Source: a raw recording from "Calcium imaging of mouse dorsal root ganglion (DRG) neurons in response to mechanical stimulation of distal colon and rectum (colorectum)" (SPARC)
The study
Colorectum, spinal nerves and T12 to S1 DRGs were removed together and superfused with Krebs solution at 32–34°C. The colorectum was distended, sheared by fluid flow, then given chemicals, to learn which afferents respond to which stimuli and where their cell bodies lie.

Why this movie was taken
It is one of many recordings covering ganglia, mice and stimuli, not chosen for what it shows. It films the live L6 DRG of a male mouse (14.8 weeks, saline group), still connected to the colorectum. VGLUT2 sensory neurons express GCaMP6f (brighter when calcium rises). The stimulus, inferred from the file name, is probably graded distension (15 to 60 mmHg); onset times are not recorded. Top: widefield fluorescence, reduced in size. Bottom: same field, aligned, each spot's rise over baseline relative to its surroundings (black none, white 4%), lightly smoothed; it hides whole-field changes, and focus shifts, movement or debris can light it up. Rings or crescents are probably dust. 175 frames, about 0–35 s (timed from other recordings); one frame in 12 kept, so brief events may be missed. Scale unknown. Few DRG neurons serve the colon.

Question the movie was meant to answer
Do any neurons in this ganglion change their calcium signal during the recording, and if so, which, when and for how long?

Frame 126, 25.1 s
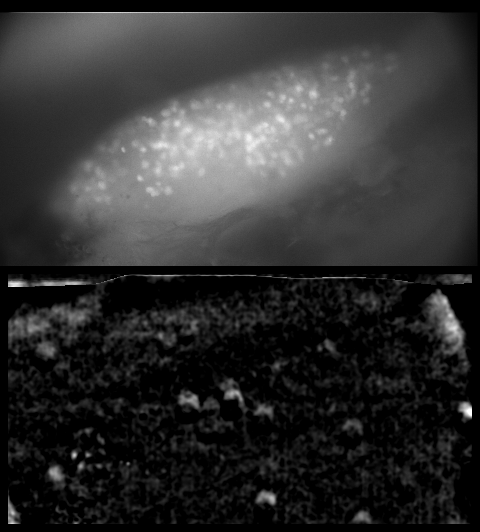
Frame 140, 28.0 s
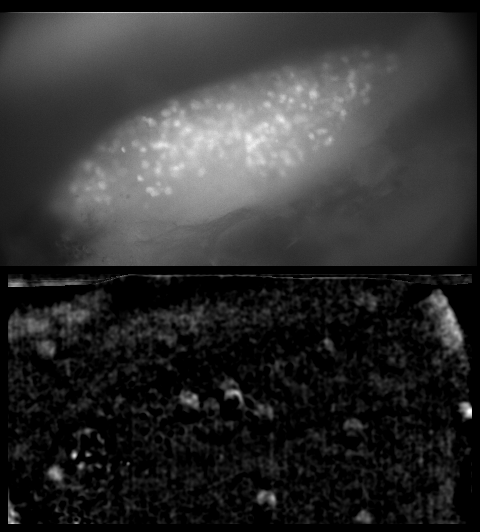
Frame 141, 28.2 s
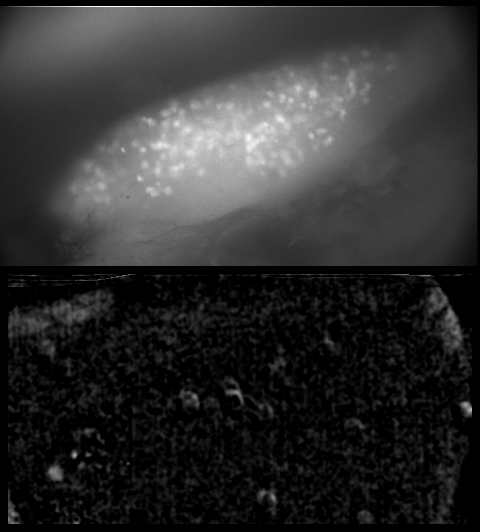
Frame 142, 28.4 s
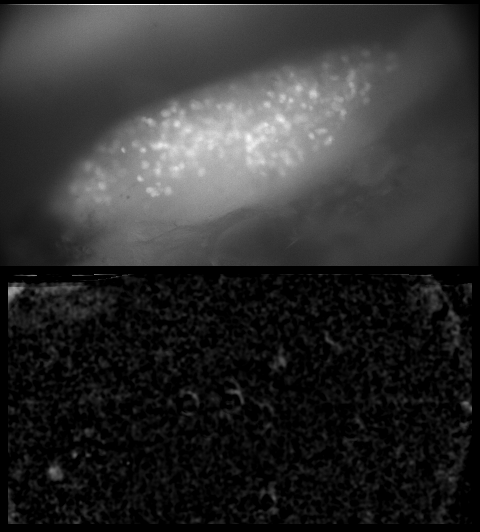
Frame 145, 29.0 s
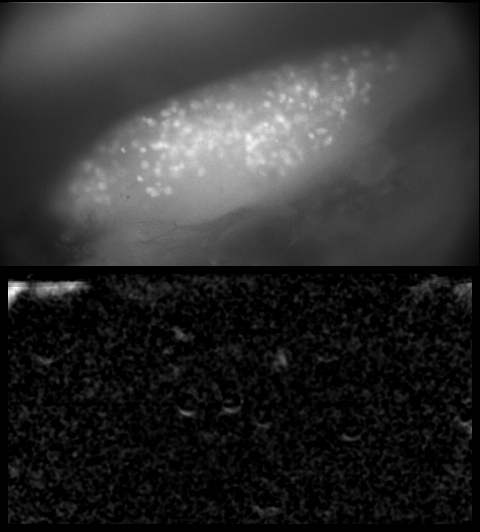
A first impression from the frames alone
The tapered-end source outlasts tissue recoil after release, as decaying somatic calcium would. Seen: at 28.2 to 28.4 s the ganglion recoils and the specks by the dim soma collapse with it. The blurred source keeps about four-fifths, then about half, of its rise, and is nearly gone by 29.0 s. The release at 21.5 to 22.1 s shows the same order. Known: GCaMP6f clears over some hundreds of milliseconds after firing stops, slower than an elastic recoil. Inference: the specks act as an internal movement control, so part of the source's signal is probably calcium in an out-of-focus stretch-sensitive afferent. This is the best evidence in the movie for a neuronal response, but the cell is unresolved and the lag spans only a few frames.

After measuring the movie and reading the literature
Blurred gut-sensing nerve cell, partly masked by movement
A blurred spot at the tip of a mouse sensory ganglion is most likely a real gut-sensing nerve cell, because it lights up without matching movement when fluid flows through the gut, but its slow fading after gut stretch cannot by itself be told apart from slow refocusing of the tissue.

The argument as first made is weaker than it looked: against local focus, the strictest control, the source does not clearly lag in any of 4 releases or 4 onsets by area. The release at 21.5 s, offered as a repeat, does not separate it from dust or specks either. A calcium-insensitive reference and full-rate frames, which would settle this, are not available.

What was described at 28 s is nonetheless there. In unsmoothed pixels the source keeps 0.84, 0.50, 0.42 and 0.26 of its rise over frames 141-144, while specks keep 0.44, 0.20, 0.18, 0.03 and dust 0.55, 0.21, 0.06, 0.13. Its decay is 0.70 s against 0.23-0.29 s for those two and 0.41 s for tapered-end sharpness. None of 484 control sites retains as much light. So it outlasts displacement in 1 of 4 releases, and mostly follows refocusing.

The better evidence that a cell lies there comes from the shear-flow movie of the same ganglion, aligned within a pixel. At the same place a soma-sized disc rises 3.05%, matched by none of 436 control sites. Sharpness and dust barely change, and the sharpness relation seen in the main movie would predict only 0.07%. The disc decays over about 4 s. Other mice show nothing at that camera position, so it is not dust.

In the main movie the source rises in 4 of 4 displacement steps of roughly 5 s, as the published 15-60 mmHg protocol would give. Sharpness and displacement grade the same way, so size cannot be read as firing.

Best explanation: an out-of-focus colorectal afferent, perhaps answering both flow and distension, whose stretch signal mixes calcium with refocusing. That a responding cell is present is about 92% likely; that calcium contributes during stretch, about 65%. Brightness, position and timing are seen. Calcium as the cause during stretch, pressure labels, afferent class and identity across the two movies are inferred. Two adjacent cells remain possible since fitted centres differ by up to 4 px. Everything concerns one source in one ganglion of one mouse.

Neither cell type nor response is new. The nearest paper opened, PMC6513768, reports 18.4% muscular-mucosal afferents widespread in L6; the source paper, PMC7991386, uses the same classes and warns of false signals from movement. What remains is a caution: outlasting recoil is not proof of calcium unless focus is controlled too.

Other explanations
(a) Focus or tilt change alone explains the stretch signal, about 30%: tapered-end sharpness rises about 12%, grades with the steps (2.68, 3.95, 6.36, 10.95) and recovers slowly. Against: at release 4 the residual is a single soma-sized blob not matched at 484 control sites, and the same place is active under shear with flat sharpness. A resting cell just below focus that is brought into focus by stretch would still fit. (b) Two neighbouring cells, one per stimulus, about 10%: fitted centres differ by up to about 4 px, with sigmas 5-7 px; the early shear response (54.3, 204.8) overlaps the main source. (c) Dust unmasked by displacement, about 1%: dust rings recur across mice, this spot does not. (d) Shading at the ganglion edge, about 3%: residual motion is about 0.3-0.5 px and edge controls mostly stay within ±1%, extremes about -1.5%. (e) Display smoothing as the origin of the lag: excluded, since it persists in unsmoothed pixels. (f) A non-neuronal source: unlikely with VGLUT2-driven expression (record; inference).

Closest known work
Nearest: PMC6513768 (opened in passages): same preparation and stimuli, 791 colorectal afferents, 90.8% in L6, of which 18.4% muscular-mucosal and 34% low-threshold muscular, both widespread. Same kind of response; differs in resolved somata and low DRG movement. PMC7991386 (opened in passages): source-lab paper, 456 afferents, same classes, motion alignment. PMC6709205 (opened in passages): GCaMP6s decay parameters in parvalbumin DRG neurons; other indicator and cells. PMC5138832 (not opened, abstract): faster GCaMP6f variants. Left as new: nothing biological, only a caution about using recoil lag as proof of calcium.

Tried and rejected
Specks as a complete movement control: insufficient, focus recovers more slowly. Release 3 as replication: failed. Lagged dust on top of instantaneous dust+sharpness+specks over frames 113-160: R2 0.940 to 0.969, dAIC 28, optimistic because frames are autocorrelated. Kinetic comparison: in the distension movie 20200328 four fitted transients of one soma gave tau 0.50-1.01 s, but two other somata gave 3.05±0.21 and poorly fitted 1.8-5.7 s; and this source itself decays at 3.9 s under shear, so 0.70 s is compatible with, not diagnostic of, calcium. Excerpting: one frame in 12 kept (about 0.2 s) makes the lag 1-2 frames; 8-bit depth, reduction in size and alignment could blur its size but cannot explain a 3% local rise in the shear movie. Widefield projection leaves depth and cell identity unresolved. Two other post-release spots, (178,69) and (282,95), were not pursued.

